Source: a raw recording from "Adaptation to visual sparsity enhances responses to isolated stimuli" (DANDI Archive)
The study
The authors image genetically targeted neurons of the motion-vision pathways in living, head-fixed flies viewing light and dark patterns. They ask how these neurons adapt to stimulus sparsity, that is, whether contrast changes are rare and isolated or dense. The optic lobe is built of repeating columns serving neighbouring points of the visual field, and splits signals into ON (brightening) and OFF (darkening) pathways.

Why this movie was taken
It is one of many recordings across cell types (others include L3, Tm1 and Tm3). Here L1 lamina neurons, an input to the ON pathway, express GCaMP6f (brighter = more calcium) in a female 2-7 days old. One optic-lobe plane is shown for one minute, starting 5.3 min into a 15 min recording. Top: fluorescence. Bottom: change from each pixel's clip median (grey none, white brighter, black dimmer). Four raw frames are averaged per frame, about 0.31 s apart at the stated 13 frames/s (the file also carries a conflicting rate of 3). Background is subtracted and images smoothed. Stimulus identity and timing, and scale, are not recorded. Speckle is photon noise; paired black and white edges may be motion; faint stripes may be stimulus light. The view may be rotated or mirrored. The clip was not chosen for its content and may be uneventful.

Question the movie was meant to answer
Does calcium in L1 neurons change during visual stimulation, where and when, and do different parts of the field change together or separately?

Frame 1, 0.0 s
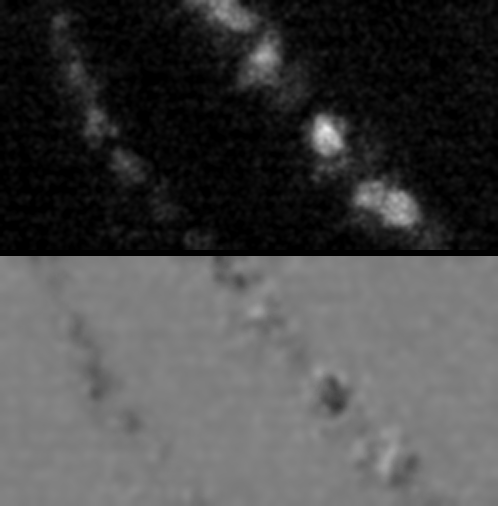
L1 neurons carry the output of photoreceptors R1-R6 from the lamina into the medulla, one cell per column, so neighbouring terminals report neighbouring points of the visual field. In other work, light makes photoreceptors release histamine, which opens chloride channels and hyperpolarises L1; calcium in its terminals falls at brightening and rises at darkening. L1 releases glutamate, which inhibits ON-pathway targets such as Mi1 and Tm3, so less release at brightening lets those cells depolarise. The experiment asks how such signals adjust when contrast changes are rare or dense.

Each L1 axon arborises in medulla layers M1 and M5, so the two roughly parallel rows of GCaMP6f-filled swellings are probably those two layers, though this frame cannot say which is which. One row has large, bright, separate swellings, probably single columns or small groups; the other is fainter, from lower calcium, less indicator or poorer focus.

Calcium now appears slightly below its typical level along much of the faint row, where the dimming is mostly one-signed. The bright row is mixed: one terminal is clearly dimmer, but adjoining lighter and darker edges there suggest tissue displacement. With unknown stimulus timing, one frame cannot separate a light-driven drop from baseline drift.

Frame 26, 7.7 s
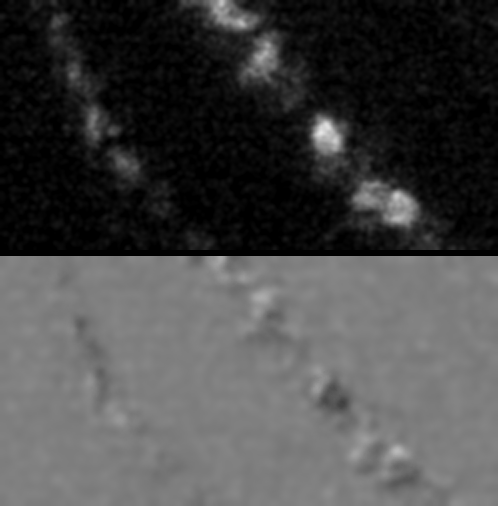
L1 terminals start slightly low in both rows and recover together over the first few seconds, with no strong response to light. Between 0 and about 4 s the bright-row terminals climb from as much as 14% below their typical level to within a few per cent of it, and the faint row recovers from 18% below. The isolated terminal is part of this shared recovery rather than a separate case. A slow change of a few per cent in many columns could be a small calcium rise, but the brain also shifts briefly toward the faint row at 0.6 s, so recovery from a small change of position or depth is at least as likely.

After that the columns stay close to typical, and the faint row only fluctuates from frame to frame. At 7.7 s several bright-row terminals have a lighter edge on the same side and a darker one opposite, so that late pattern is probably the tissue moving slightly, perhaps with the fly's own movements. L1 signals contrast through graded voltage, so a strong full-field light change would be expected to move many terminals far more than this. None is evident here, although brief or weak responses could be missed.

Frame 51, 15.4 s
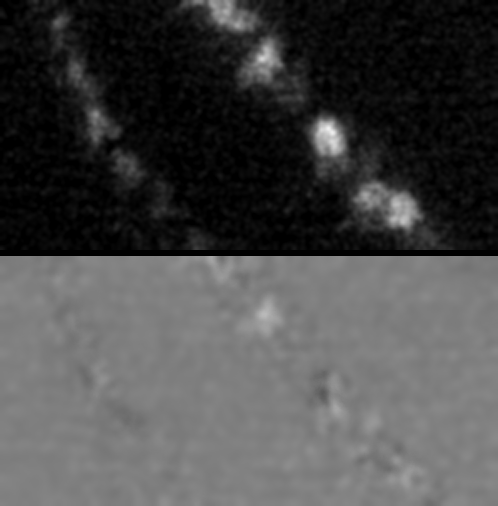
The L1 terminals of the whole bright row dim together here and then recover, so this is not one column acting alone. The isolated terminal falls furthest, about 14% below its typical level at 9.2 s, but the terminal above it, the uppermost terminal and the pair below also dip by roughly 5-11% between 8.9 and 9.8 s, and the faint row is about 10% low. All are back near typical by about 13 s, and the row is slightly above it at 14-15 s, most clearly in the terminal above the isolated one.

Brightening across these columns could hyperpolarise L1, close its calcium channels and lower calcium in all of them. However, the brain shifts briefly toward the faint row at 9.2 s, at the bottom of the dip, much as it did at 0.6 s when the row was also low. A small movement, with some arbor leaving the imaged plane, is therefore the simpler account, and the isolated terminal may dip most because it is the most compact. From 12.9 s its darker and lighter edges lie opposite to those at 7.7 s, consistent with the brain shifting back. No strong field-wide response is evident.

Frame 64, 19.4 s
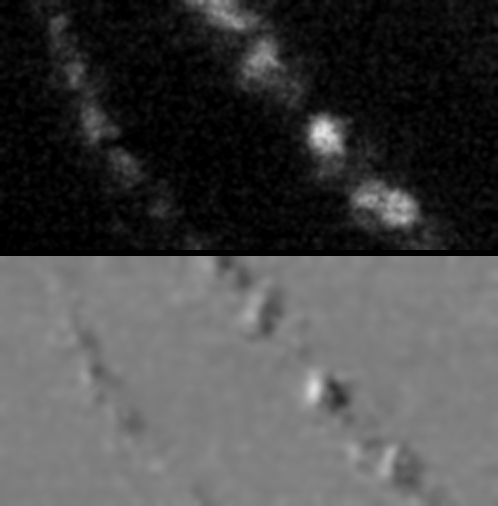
The L1 terminals of the bright row sink together by a few per cent over these 4 s, and the brain moves slightly beneath the microscope as they do. The isolated terminal goes from about 8% above its typical level at 16.6-17.2 s to 5% below it at 18.2 s, and the uppermost terminal, the one above the isolated one and the pair follow to about 4-9% below by 19.1 s. The faint row is mostly low and noisy.

At 16.6 s several bright-row terminals have darker edges on one side and lighter edges on the other. By 19.4 s the pairs have reversed, with weaker traces in the faint row, as the tissue shifts toward the faint row. Calcium entry in separate columns would not be expected to produce such matching pairs, whereas muscle contractions or fly movements could shift all of them together.

This is the third time the bright row has been low while the brain shifted that way, after the start of the clip and 9.2 s. A recurring movement, changing depth as well as sideways position, is the likeliest explanation, although a weak shared fall in calcium is not excluded.

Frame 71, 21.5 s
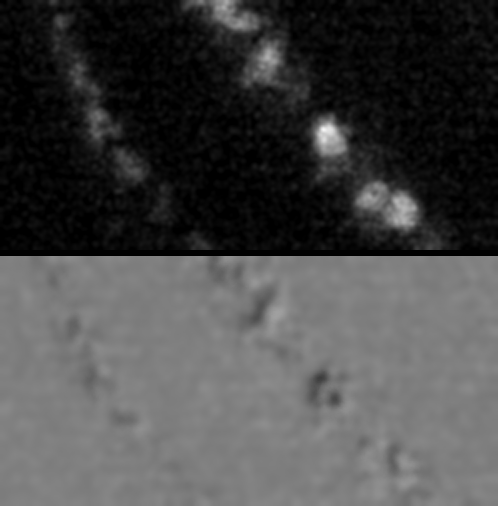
The brain moves back into place and the L1 terminals of the bright row begin to recover from a shared low, without a clear response to light. The strong edge pairs of 19.4 s largely vanish by 19.7 s in several terminals at once, as a shared displacement would predict. The dimming outlasts them: at 19.7-20.0 s the uppermost terminal and the one above the isolated one are still about 8-11% low and the isolated terminal a few per cent low, and all are within about 4% of typical by 21.5 s. At that time the terminal above the isolated one shows a weaker pair with its edges reversed, so the tissue is probably moving again.

The delay means that sideways movement alone does not explain the low. Depth may settle more slowly than sideways position, or calcium may have been slightly lower in several columns. The isolated terminal's dark patches change shape between frames, favouring small movements and noise over a timed light-driven drop in that cell. The faint row is also low at 20.0 s and back near typical by 21 s.

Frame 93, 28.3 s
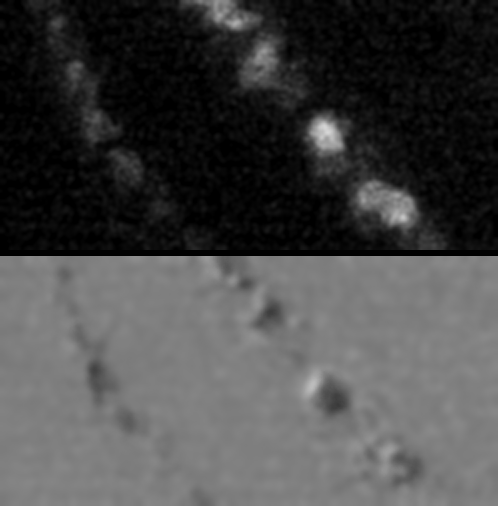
The L1 terminals swell slightly and then dim together, a slow change shared by both rows. The uppermost bright-row terminal reaches about 13% above its typical level at 25.2 s, with smaller gains in the other bright-row terminals, and the faint row peaks nearly 20% up at 26.2 s. Both rows are falling by 27.4-27.7 s, and at 28.3 s the faint row is about 18% low and most bright-row terminals 5-9% low.

The fall starts before the displacement at 28.3 s, when the isolated terminal moves slightly toward its upper neighbour with a lighter leading edge and a darker trailing side. Brightening across many columns could hyperpolarise L1 and lower calcium in both layers, and a change beginning ahead of the visible shift leaves that possible. A slow change in depth ending in a sideways jerk would look similar, and the bright row has now dipped at about 9, 19 and 28 s, each time with a shift toward the faint row. That repetition, roughly every 9-10 s, suggests a rhythmic movement rather than separate responses, although a weak rhythmic calcium signal in many columns is not excluded.

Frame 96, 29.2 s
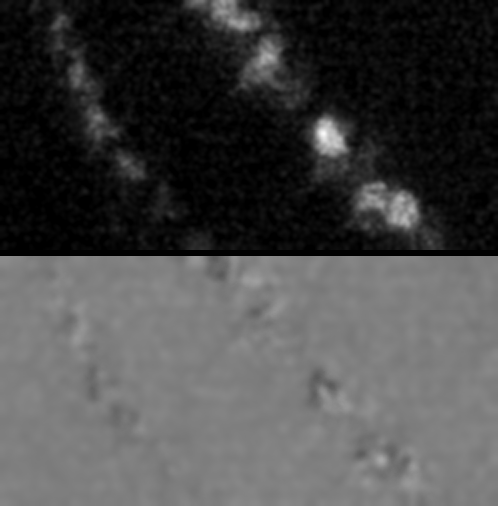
The L1 terminals regain their typical brightness in both rows within about 0.9 s, so the shared dimming at 28.3 s was brief and most likely came from the brain moving out of focus and back. The isolated terminal loses its lighter leading edge by 28.6 s but stays mostly dim. It is only partly dim at 28.9 s, and by 29.2 s has a faint pair with the darker edge toward its upper neighbour, so the tissue has returned and slightly overshot. The two swellings below separate again, as expected if the original slice of the arbors came back into focus.

The faint row recovers over the same frames. Because some dimming outlasts the sideways shift at 28.6 s, a short calcium drop in many columns, as brightening could cause, is not excluded; GCaMP6f could follow a change this fast. Depth recovering a little later than sideways position would look the same, and the refocused swellings favour that.

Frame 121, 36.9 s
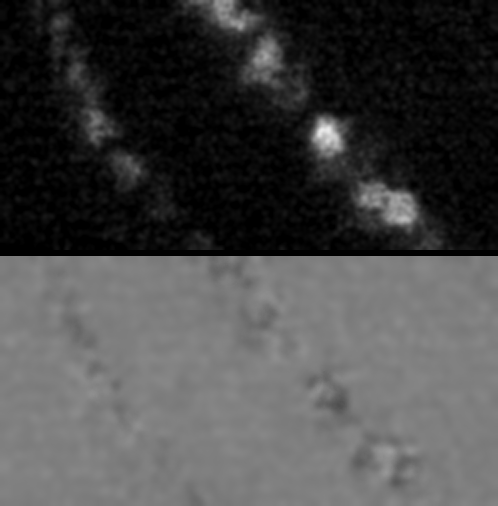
The L1 terminals of the bright row brighten slightly together and then sink again, continuing the slow rhythm seen earlier. The isolated terminal is about 12% above its typical level at 32.0 s, the terminal above it about 10% at 33.2 s and the uppermost one about 12% at 33.5 s, so the lightening at 33.2 s is not confined to one column. By 36.6-36.9 s most bright-row terminals are a few per cent below typical. The faint row barely joins the rise and is patchily low at 35.4-36.6 s.

Darkening across these columns could depolarise L1 and open its calcium channels, but the change is small and gradual. From 33.5 to 34.8 s the tissue is displaced away from the faint row, giving matching lighter and darker edges, and the isolated terminal's edges strengthen and change direction by 35.7 s before mostly fading. The peaks near 15, 25 and 33 s have each come with shifts in this direction, and the lows mostly with shifts the other way. A recurring movement with some change in depth is the likeliest cause, with no clear response to light.

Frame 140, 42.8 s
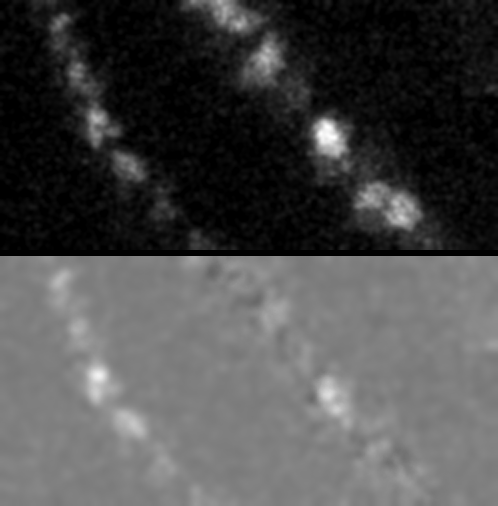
L1 terminals in many columns raise their calcium together, the first clear response in this clip. Through 42.2 s the terminals stay within their usual small fluctuations. The faint row is about 14% up at 42.5 s and 60% up at 42.8 s, with every swelling gaining by roughly 45-75%. The isolated terminal of the bright row rises by about 20%, while its neighbours rise only by about 5-10%, little more than their normal variation.

The light reaching the fly probably changed at this moment. The faint stray-light stripes present in every earlier frame vanish at 42.5 s, within a frame of the first rise. Darkening over much of the visual field would lower histamine release from photoreceptors, letting L1 depolarise and open its calcium channels, so a darker or newly patterned screen fits the direction of the change. The movie does not record which it was.

A small shift at 41.8-42.2 s is no larger than earlier ones, and those changed the faint row by at most about a fifth, so movement or depth cannot readily account for this. If the rows are M1 and M5, the relative rise is much larger in one layer, perhaps because its arbors respond more or start from lower calcium.

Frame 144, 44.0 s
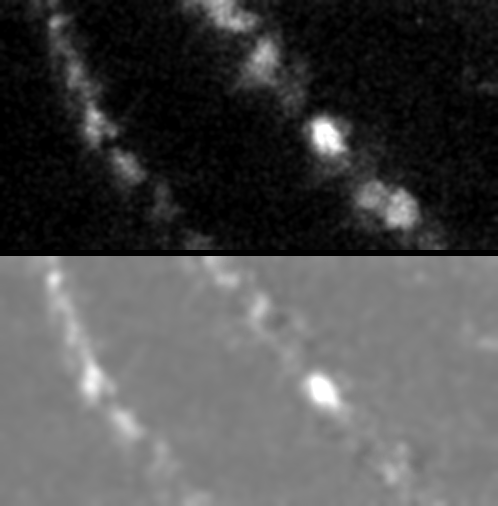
The L1 terminals keep and strengthen their raised calcium over the next 1.2 s, so the rise at 42.8 s was not a one-frame fluctuation. The faint row dips to about 40% above its earlier level at 43.1 s and reaches almost 80% by 44.0 s, forming a nearly continuous band through its upper columns. The isolated terminal climbs steadily from about 20 to 37%. The uppermost bright-row terminal is now about 18% up, the one above the isolated one 15% and one of the pair 11%, so the response includes more of the bright row than at first.

GCaMP6f usually fades within about a second of a brief calcium pulse, so a signal this steady needs continuing calcium entry. Maintained or repeated darkening could provide it: in other work, L1 calcium has a sustained component that is higher at lower luminance (PMC8967382). The stray-light stripes remain absent, as expected if the screen is still in its new state.

The gain is uneven. Columns may see different light levels, or arbors may differ in resting calcium and indicator, but the positions and outlines of the swellings give no sign of a new focal plane.

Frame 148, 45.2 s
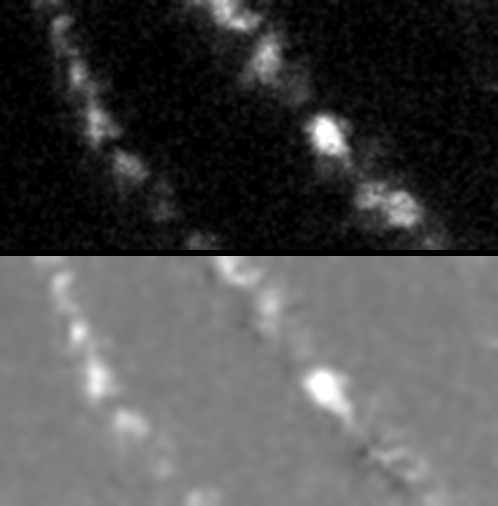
The L1 terminals hold their raised calcium for a further 1.2 s, and the rise now includes much of the bright row. The faint row stays about 75-90% above its earlier level, with every bead raised at 45.2 s. The isolated terminal reaches about 45% and begins to exceed the display's range at its centre, so its true rise is somewhat larger. The uppermost terminal is about 27% up and the one above the isolated one 18%, while the pair below gains little.

After more than 2 s, calcium must still be entering, since GCaMP6f would otherwise have faded. Sustained or repeated darkening that keeps L1 depolarised is the likeliest reason, given that the stray light changed as the rise began.

The beads look more separate against the background, but they are no narrower and have not moved, so this is brighter signal rather than better focus. The isolated terminal's tapering extension toward the pair may be another part of its arbor becoming visible as it brightens. The weak response of the pair shows that neighbouring arbors do not contribute equally, whether because of what their columns see or how much calcium they admit.

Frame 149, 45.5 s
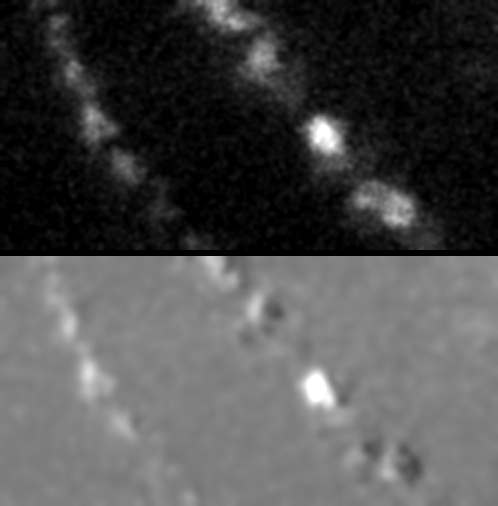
The brain shifts abruptly toward the faint row within this 0.3 s, and the L1 signal falls at the same time in both rows. The terminal above the isolated one and both swellings below gain a lighter edge toward the faint row and a darker edge on the far side, as expected if all the arbors were carried along together. This displacement probably explains much of the pattern in the bright row.

It explains less of the faint row, whose signal drops from about 80 to 49% above its earlier level along its whole length. A sideways shift of about one image pixel would move that row without removing a third of its rise, so calcium may also be falling in many columns, as a brief brightening could cause. A simultaneous change in depth is the alternative, and one frame cannot separate the two.

The isolated terminal falls less, from about 45 to 34%, and remains strongly and mostly one-signedly raised. Its tapering extension largely disappears as the tissue moves, which fits part of the arbor leaving the plane. The uppermost terminal loses about half of its gain, and the pair shows no net rise.

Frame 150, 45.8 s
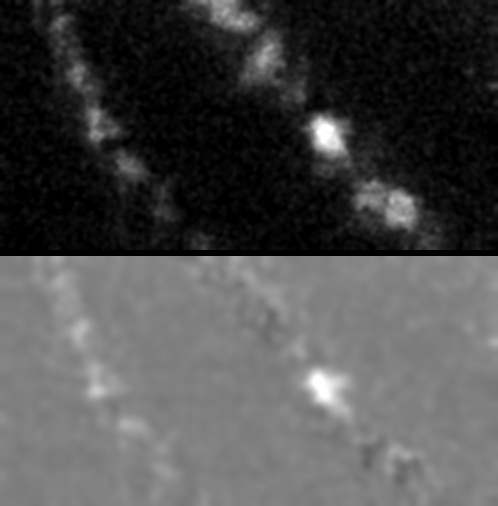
The brain springs back within 0.3 s, but the faint row of L1 terminals stays at its reduced level, so its fall at 45.5 s was not simply sideways displacement. The strong edge pairs in the terminal above the isolated one and in the two swellings below mostly fade, as expected if the tissue returned close to its earlier position. The faint row is nevertheless still about 45% above its earlier level, compared with 80% at 45.2 s, and the uppermost bright-row terminal also stays at about 11% rather than 27%.

A fall that outlasts the movement and is shared by both rows suggests that calcium entry has eased in many columns, as a brief brightening or the end of a darkening would cause. A depth change recovering more slowly than position remains possible.

The isolated terminal keeps its raised signal through the return, at about 37%, so movement did not make it brighter. Its increase has lasted about 3 s, which implies continuing calcium entry in that column. It therefore follows the other terminals in its initial rise but not in this decline.

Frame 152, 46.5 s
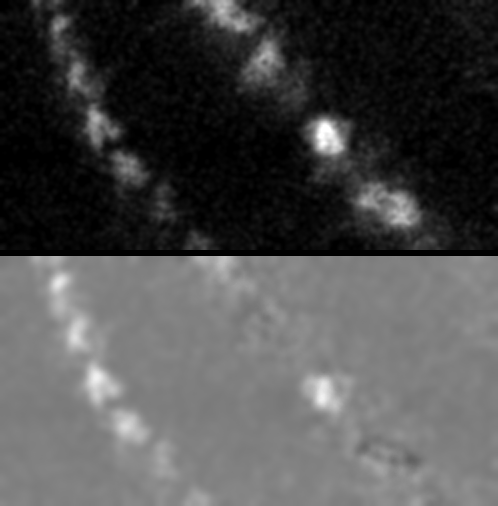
Calcium in the faint row of L1 terminals recovers sharply while the isolated terminal declines. The faint row stays at about 50% above its earlier level at 46.2 s and jumps to 83% at 46.5 s, with every segment taking part. The uppermost bright-row terminal gains a little, from about 11 to 17%, whereas the isolated terminal falls from 37 to 26%, still well above its earlier level.

The faint row's low lasted through three frames, most of them after the brain had returned, and its recovery came without a comparable shift. A real fall and rise of calcium shared by many columns, following changes in light, fits this better than movement. GCaMP6f can rise within about 0.3 s of renewed calcium entry.

The isolated terminal's opposite course means the whole imaged field did not respond as one. Its column may be seeing different light, or its calcium may build up and clear more slowly. A tilt would favour one layer over the other, but the uppermost terminal belongs to the same row as the isolated one and changes with the faint row instead.

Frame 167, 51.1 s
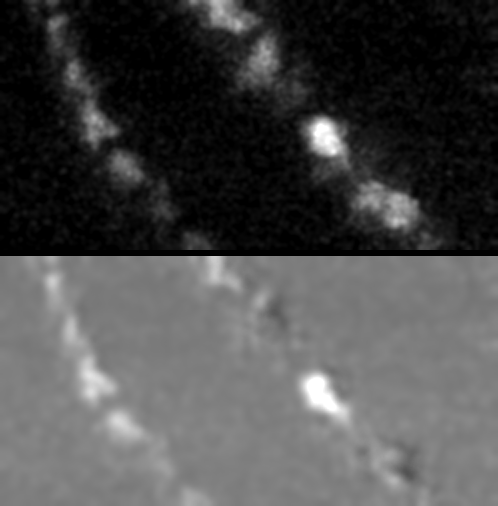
The isolated L1 terminal climbs slowly again while the faint row's calcium rises and falls quickly around a high mean. The isolated terminal goes from about 25% above its earlier level at 46.8-48.0 s to 41% at 51.1 s, close to what it reached at 45.2 s. The uppermost bright-row terminal climbs over the same seconds, from about 5% at 47.7 s to 27% at 50.8 s, so the slow increase is not confined to one column.

The faint row swings between about 50 and 98%, often within 0.3 s, with its segments moving together. Before 42 s it varied by only a few per cent even though the brain was moving by similar amounts, so these swings are probably calcium following rapid changes in light. The slower bright-row climb could be calcium accumulating in those arbors under repeated darkening.

Sideways movement contributes little until 51.1 s, when the terminal above and the pair below become lighter toward the faint row and darker on the far side. The faint row's drop from 98 to 66% between 50.8 and 51.1 s coincides with that shift, so movement may contribute to that one fall.

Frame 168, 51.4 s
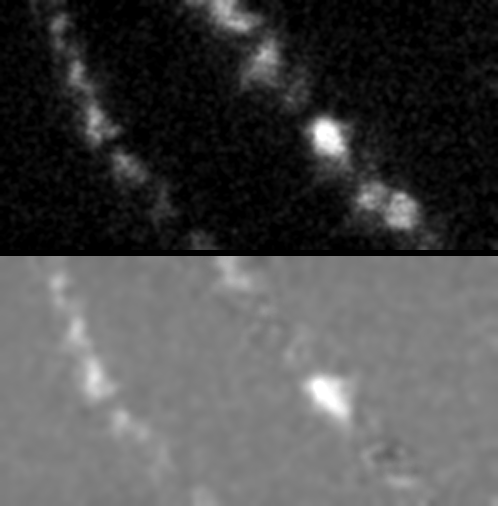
The brain springs back within this 0.3 s and the isolated L1 terminal keeps all of its increase, so the sideways shift at 51.1 s did not cause its climb. It stands at about 44% above its earlier level, marginally higher than in the frame before, and its dark flank is gone. Calcium in that column has therefore stayed raised for about 9 s, which needs continuing entry.

The terminal above loses its edge pair and returns to near its earlier level, and the pair below separates into two outlines with almost no net change, as expected once the tissue is back in position. The faint row remains about 59% above its earlier level, slightly down from 66%, although the brain has returned. As at 45.8 s, its lower level outlasts the shift, so an easing of calcium entry in many columns is likelier than displacement alone. The uppermost terminal holds at about 17%.

No new shared rise appears here. The strong isolated terminal beside an almost unchanged pair still shows that neighbouring arbors respond by very different amounts.

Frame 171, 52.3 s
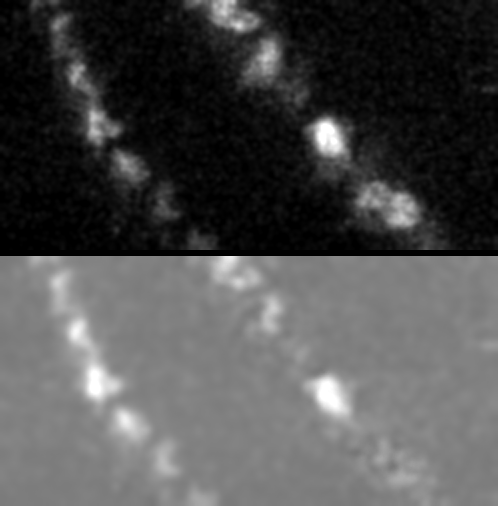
L1 terminals throughout both rows raise their calcium together within about 0.3 s, the broadest shared response so far. The faint row first falls to about 36% above its earlier level at 51.7 s and is at 50% at 52.0 s. By 52.3 s it has doubled relative to its earlier level, with every segment up by 100% or more. The uppermost bright-row terminal jumps from about 13 to 33%, the terminal above the isolated one from 8 to 20%, and both swellings of the pair reach about 8-11%. The isolated terminal gains only slightly, from 36 to 38%.

Darkening across much of the visual field would depolarise L1 and let calcium into both layers at once, which fits a rise of one sign in so many columns. A tilt would be expected to lift one row at the expense of the other, and sideways movement would leave dark flanks, which are largely missing.

The isolated terminal takes little part, perhaps because it was already strongly raised or because its column sees different light. The rise occupies one frame so far, so whether it persists is unknown.

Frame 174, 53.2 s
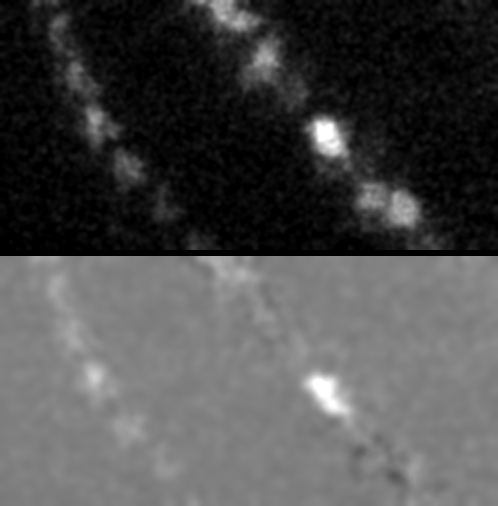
The L1 terminals lose much of the shared rise within 0.9 s, again together across both rows. The faint row falls from about 106 to 81% above its earlier level at 52.6 s, rebounds to 91% at 52.9 s and drops to 45% at 53.2 s. The uppermost bright-row terminal follows the same sequence at 33, 23, 26 and 18%, and so does the terminal above the isolated one. The pair returns to its earlier level. The isolated terminal holds at about 40% throughout.

GCaMP6f can decay this fast once calcium entry stops, so a brief darkening followed by a smaller second pulse would produce the pattern. The shared timing in both rows argues against a tilt, which would move them in opposite directions, and little sideways movement accompanies the fall.

The faint row remains clearly raised even at its low, so calcium entry has eased rather than ended. The isolated terminal's steadiness suggests that calcium there is held up by a slower process, by different light at its column, or by slower clearance. Its centre also exceeds the display's range, which hides part of any fluctuation.

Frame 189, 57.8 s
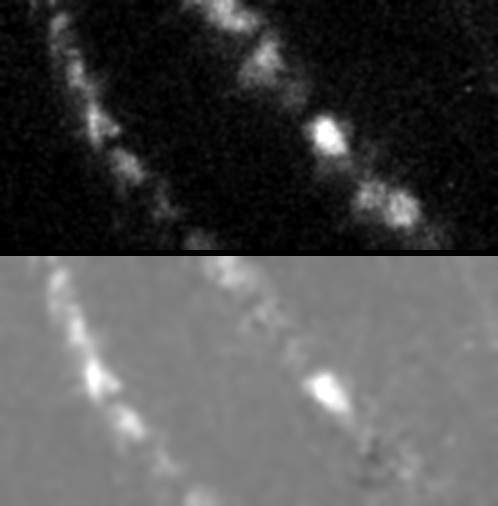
Calcium in the faint row of L1 terminals keeps fluctuating and ends at one of its highest levels, with part of the bright row following. It is about 72% above its earlier level at 53.8 s, falls to 39% at 54.2 s, then stays mostly at 70-80% from 55.4 to 57.2 s. It then drops to 36% at 57.5 s and rebounds to about 100% at 57.8 s, with every segment rising together. The uppermost terminal and the one above the isolated one show the same drop and rebound, from about 13 to 29% and 4 to 14%.

Swings this fast in both rows are probably calcium following changes in light, with darkening raising it and brightening lowering it. The brain is not displaced enough between 57.5 and 57.8 s to explain a rise of this size.

The isolated terminal is far steadier, growing from about 34% at 54.2 s to 40-48% by the end of the interval. The pair remains patchy, with one swelling up by several per cent and the other unchanged. Alongside the rapid shared fluctuations, a slower rise of calcium is therefore continuing in some bright-row arbors.

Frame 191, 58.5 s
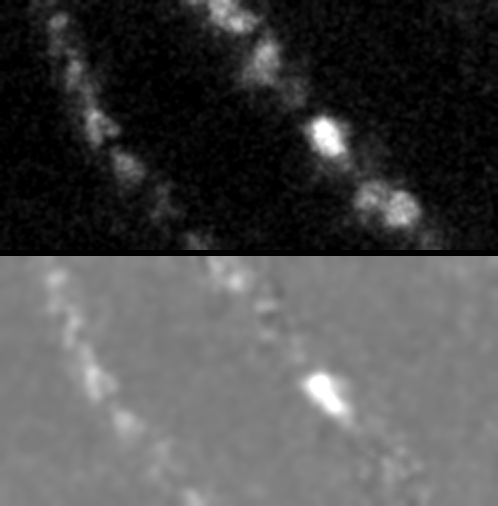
The faint row of L1 terminals loses almost half of its raised signal within about 0.6 s, falling from about 102% above its earlier level at 57.8 s to 77% at 58.2 s and 56% at 58.5 s. It fades stepwise along its whole length with no dark flanks. The uppermost bright-row terminal declines from about 29 to 22% and the terminal above the isolated one from 14 to 7%, so the fall is shared by parts of both rows.

GCaMP6f could decay this fast if calcium entry slowed in many columns, as brightening would cause, and the beads and small side branch stay resolved as they dim. That makes falling calcium the likeliest explanation. Only a small shift shows at 58.2 s, as a lighter edge beside a darker one on the terminal above the isolated one.

The isolated terminal instead rises slightly, to about 46%, and the pair stays within a few per cent of its recent level. The response is therefore shared by many columns but not uniform: some arbors follow the rapid changes and this one mainly holds a slow increase.

